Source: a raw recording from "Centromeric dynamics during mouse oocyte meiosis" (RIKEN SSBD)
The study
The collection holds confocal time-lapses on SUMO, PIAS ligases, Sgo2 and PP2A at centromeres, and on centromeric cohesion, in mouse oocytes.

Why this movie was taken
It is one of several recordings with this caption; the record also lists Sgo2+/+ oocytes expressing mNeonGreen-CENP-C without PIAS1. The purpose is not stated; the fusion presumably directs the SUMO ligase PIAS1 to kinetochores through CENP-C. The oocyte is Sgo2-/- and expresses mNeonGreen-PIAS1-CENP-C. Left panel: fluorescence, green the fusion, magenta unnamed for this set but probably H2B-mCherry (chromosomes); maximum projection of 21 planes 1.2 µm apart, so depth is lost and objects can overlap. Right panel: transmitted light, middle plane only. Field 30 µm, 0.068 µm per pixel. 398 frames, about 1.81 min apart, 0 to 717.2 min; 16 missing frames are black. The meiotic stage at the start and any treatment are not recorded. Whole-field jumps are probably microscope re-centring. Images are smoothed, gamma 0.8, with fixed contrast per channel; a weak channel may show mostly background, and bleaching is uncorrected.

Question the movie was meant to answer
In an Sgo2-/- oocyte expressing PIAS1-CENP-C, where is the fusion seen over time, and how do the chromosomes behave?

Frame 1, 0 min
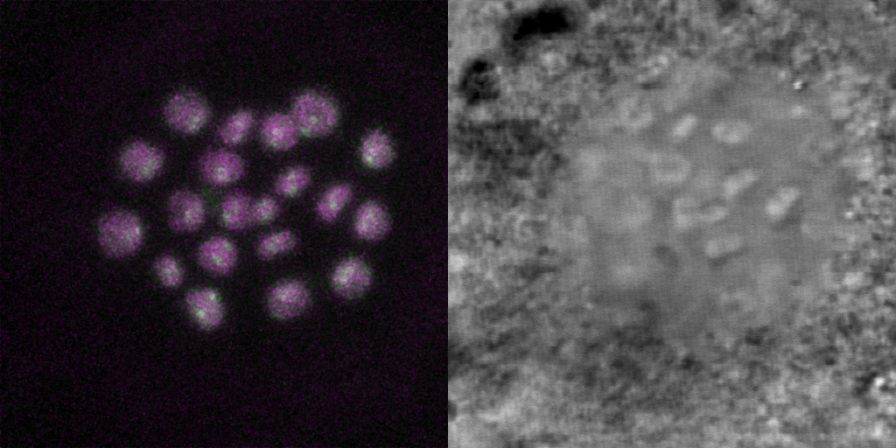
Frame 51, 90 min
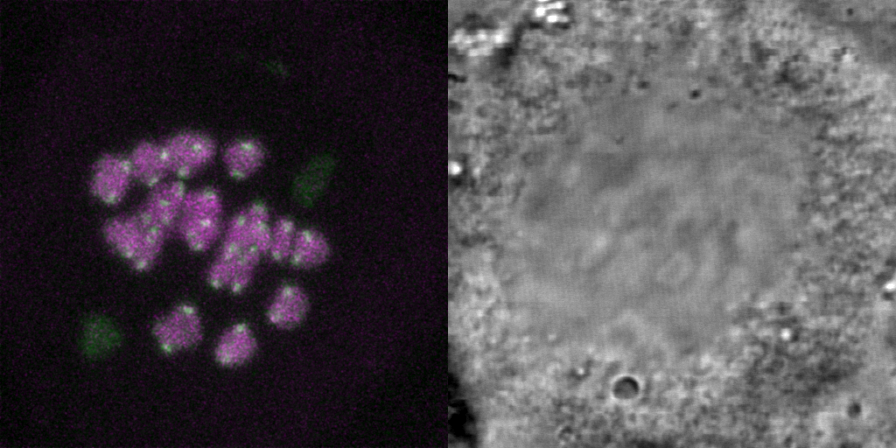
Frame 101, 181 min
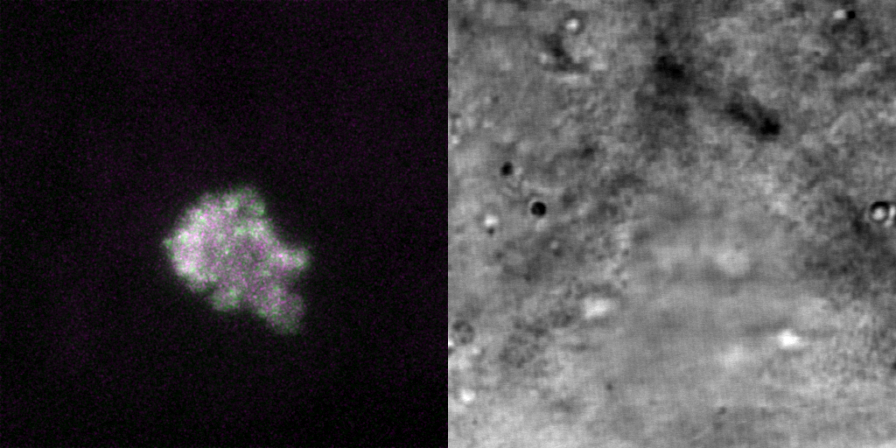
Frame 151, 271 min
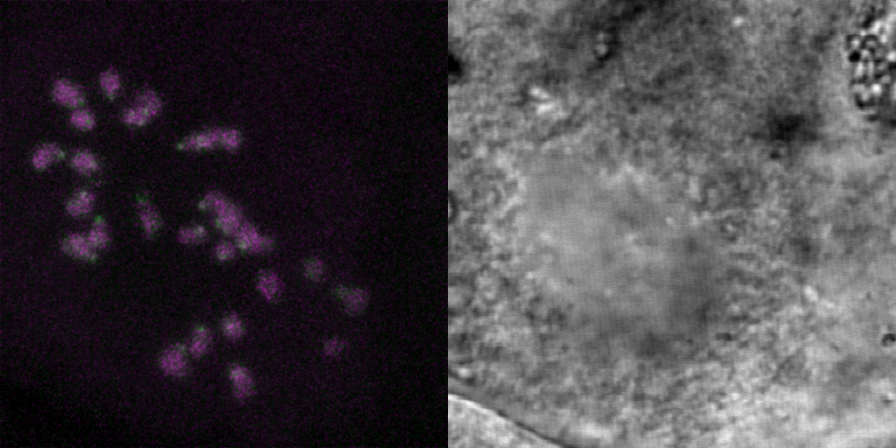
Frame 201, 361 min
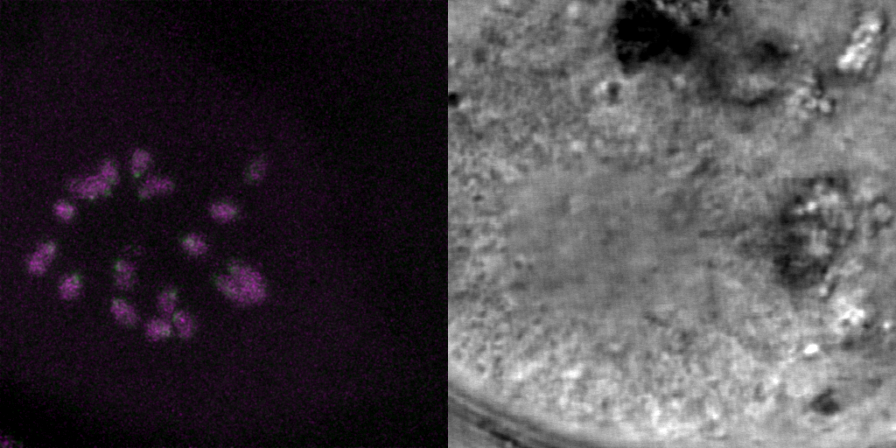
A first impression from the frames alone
A tilted metaphase I plate may be rotating into side view, rather than a late spindle becoming bipolar. The notes read 60-103 min as prometaphase spindle assembly, followed almost at once by anaphase at 105 min. A different reading fits the frames. The array is about 20 µm across at 0 min, and the plate is about 20 µm long at 101 min but only about 6-7 µm thick (my rough measurements from the contact sheet). Neighbours hardly change for an hour, which is unusual for prometaphase. Bodies look round at first and later become elongated with fusion foci at their ends. The patches start over the array and separate in projection from about 7 to 18 to 24 µm. A constant spindle about 24 µm long, tilting from roughly 17 degrees off the optical axis to nearly in-plane, would give all of this. It would also explain why only some chromosomes are in focus in transmitted light at 0 min. If so, homologs were bioriented well before 90 min, the metaphase was not abruptly short, and the apparent gain in kinetochore foci is partly a change of view. The spindle would have reoriented within about 40 min before anaphase. Changes in neighbours between 60 and 90 min could be overlap caused by the tilt.

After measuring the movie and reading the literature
Chromosome sheet seems to turn from face-on to edge-on
In this one mouse egg cell the chromosomes were probably already spread in a flat sheet seen face-on, and the spindle then seems to have tipped over within about 40 minutes so that the same sheet was seen edge-on just before the chromosomes separated.

A mouse oocyte spindle may point in any direction relative to the microscope. Seen along its axis, a metaphase plate is a round field of chromosomes; from the side it is a bar. A maximum projection hides the difference, so a spindle tipping over can look like one still being built. Depth was not available and the spindle is unlabelled, so the decisive test, a plane fitted to 3D positions, could not be run.

What is seen, in one oocyte: for over an hour the bivalents lie spread in an array about 17-20 µm across. At frames 31 and 36 all 20 of 20 can be told apart by eye. From frame 40 to 58 the array keeps its length of about 18 µm but narrows from 15 to 8 µm, and two green patches come out along the narrowing direction, from 5-8 µm apart earlier to 24.7 µm. Anaphase begins at about 105 min.

Width and separation fit a disc tilting on a rod of fixed length (r = -0.985, 14 frames). This is weaker than it looks: both are trends in time, frame-to-frame changes do not correlate (r = -0.17), and a flattening ball with separating poles would trace a similar curve.

Two things favour tilt. A single-layer array as well resolved as frame 36 is unlikely from a ball (0.00-0.03) or a shell (0.07-0.08) of chromosomes and ordinary for a disc (0.70-0.87). And sister oocyte L6 changes in both directions: patches from 25.6 to 9.0 and again 20.6 µm, while its plate opens and narrows; r is -0.95 for selected values and -0.87 for all 12. Reversal is expected of rotation, not of assembly. The turn is clear in 1 of 5 other movies, partial in 1 (Sgo2+/+) and not seen in 3.

What went against it: early widths exceed the late fit in 7 of 7 frames, by up to about 9%, leaving room for true compaction or lengthening; an automatic pair count proved unable to tell disc from ball and was withdrawn; L6 bodies are not all separable; a transmitted-light test was uninformative.

So tilt as the main cause is about 80% likely here. With an assumed 26 µm spindle the axis would go from about 15° to 72° off the optical axis. That homologs were already bioriented, or how long metaphase lasted, is not shown; a disc-like prometaphase belt, a known stage, remains possible. What drives the tilt is untested. In L6 anaphase came about 90 min after the edge-on view, so tilt need not herald it.

Published MI work already restricts measurement to spindles that stay horizontal (PMC6168559). The source paper was not found. The value is a caution: plate width, apparent spindle assembly and visible foci in these projections depend on viewing angle.

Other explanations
1. Late bipolarization with flattening, axis fixed in-plane: about 10%. For: it gives the same frame 40-58 curve, and the projection cannot exclude it. Against: 20 of 20 bivalents separable with none hidden in frames 31 and 36, unlikely for a ball (0.00-0.03), less so for a shell (0.07-0.08); reversal in L6.

2. Mixed: a face-on prometaphase belt or loose plate on a somewhat shorter spindle that compacts or lengthens while tilting: about 20%, overlapping the main explanation. For: early widths above the fit in 7 of 7 frames; belts are a known stage (PMC12457643). Against: the centre of the disc is populated rather than empty.

3. Artefact of re-centring, focus or display: under 3%. These do not compress one axis at constant length. The projection itself does create the apparent change, which is the main explanation.

4. Tilt as part of anaphase onset: disfavoured by 1 of 1 comparable oocyte. L6 is edge-on at about 116-130 min and face-on by about 160 min, and enters anaphase only at about 217 min (frame 121), when the array is broad and its plane not edge-on.

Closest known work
Nearest: PMC6168559 (passages opened). Mouse oocyte MI live imaging; size and migration were measured only in oocytes whose bipolar spindles lay in the horizontal plane and kept that orientation. Same: out-of-plane and reorienting MI spindles are recognised as something to exclude. Differs: no face-on to edge-on plate turn in the passages read. What is left as new is only this oocyte's example, with one clear repeat.

PMC12457643 (passages opened): prometaphase belt, spindle elongation, metaphase plate, with 3D spindle reconstruction and PCA of 3D chromosome positions, the test needed here. Differs: orientation to the microscope is not its subject.

PMC12214816 (passages opened): 3D spindle aspect ratio and bipolarization timing; no tilt analysis found.

PMC3898714 (passages opened): MI biorientation and congression; no tilt analysis found.

PMC8448345 (abstract from search only, a check, not opened): active spindle rotation in MII on activation, a different stage.

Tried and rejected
- Close pairs by automatic detection: main 31 of 39 frames (1-40) have at most one pair under 1.5 µm, against 0 of 5 edge-on frames. But the detector merges close bodies, so a simulated ball passes 0.60-0.73 of the time and a shell 0.70-0.78, and L6 frames taken as face-on or nearly so pass in only 1 of 8. It also finds 21 bodies on average in edge-on frames. My first comparison set detected bodies against true simulated positions and was unfair; it is withdrawn and replaced by the by-eye count.
- In L6 frame 90 I count only about 19 bodies by eye, several touching, so single-layer evidence is weaker there.
- First-difference correlation in the main movie: r = -0.17, no support.
- L6 correlation: seven values were selected after seeing them; all 12 give -0.87, dropping one clear misdetection -0.89. Most L6 separations before frame 69 and L4 separations are automatic misdetections.
- Transmitted-light defocus gradient: 7% of frames p<0.05, and it failed also where tilt is evident, so uninformative; the reader's in-focus argument is undecided.
- Nearest-neighbour tracking failed; affine tracking kept 7-12 tracks in frames 48-54.
- An apparent 12 µm separation at frames 4-10 involved a third, minor spot and was not used.
- Correction of my first draft: L6 turned back about 30-45 min after being edge-on, not 90.

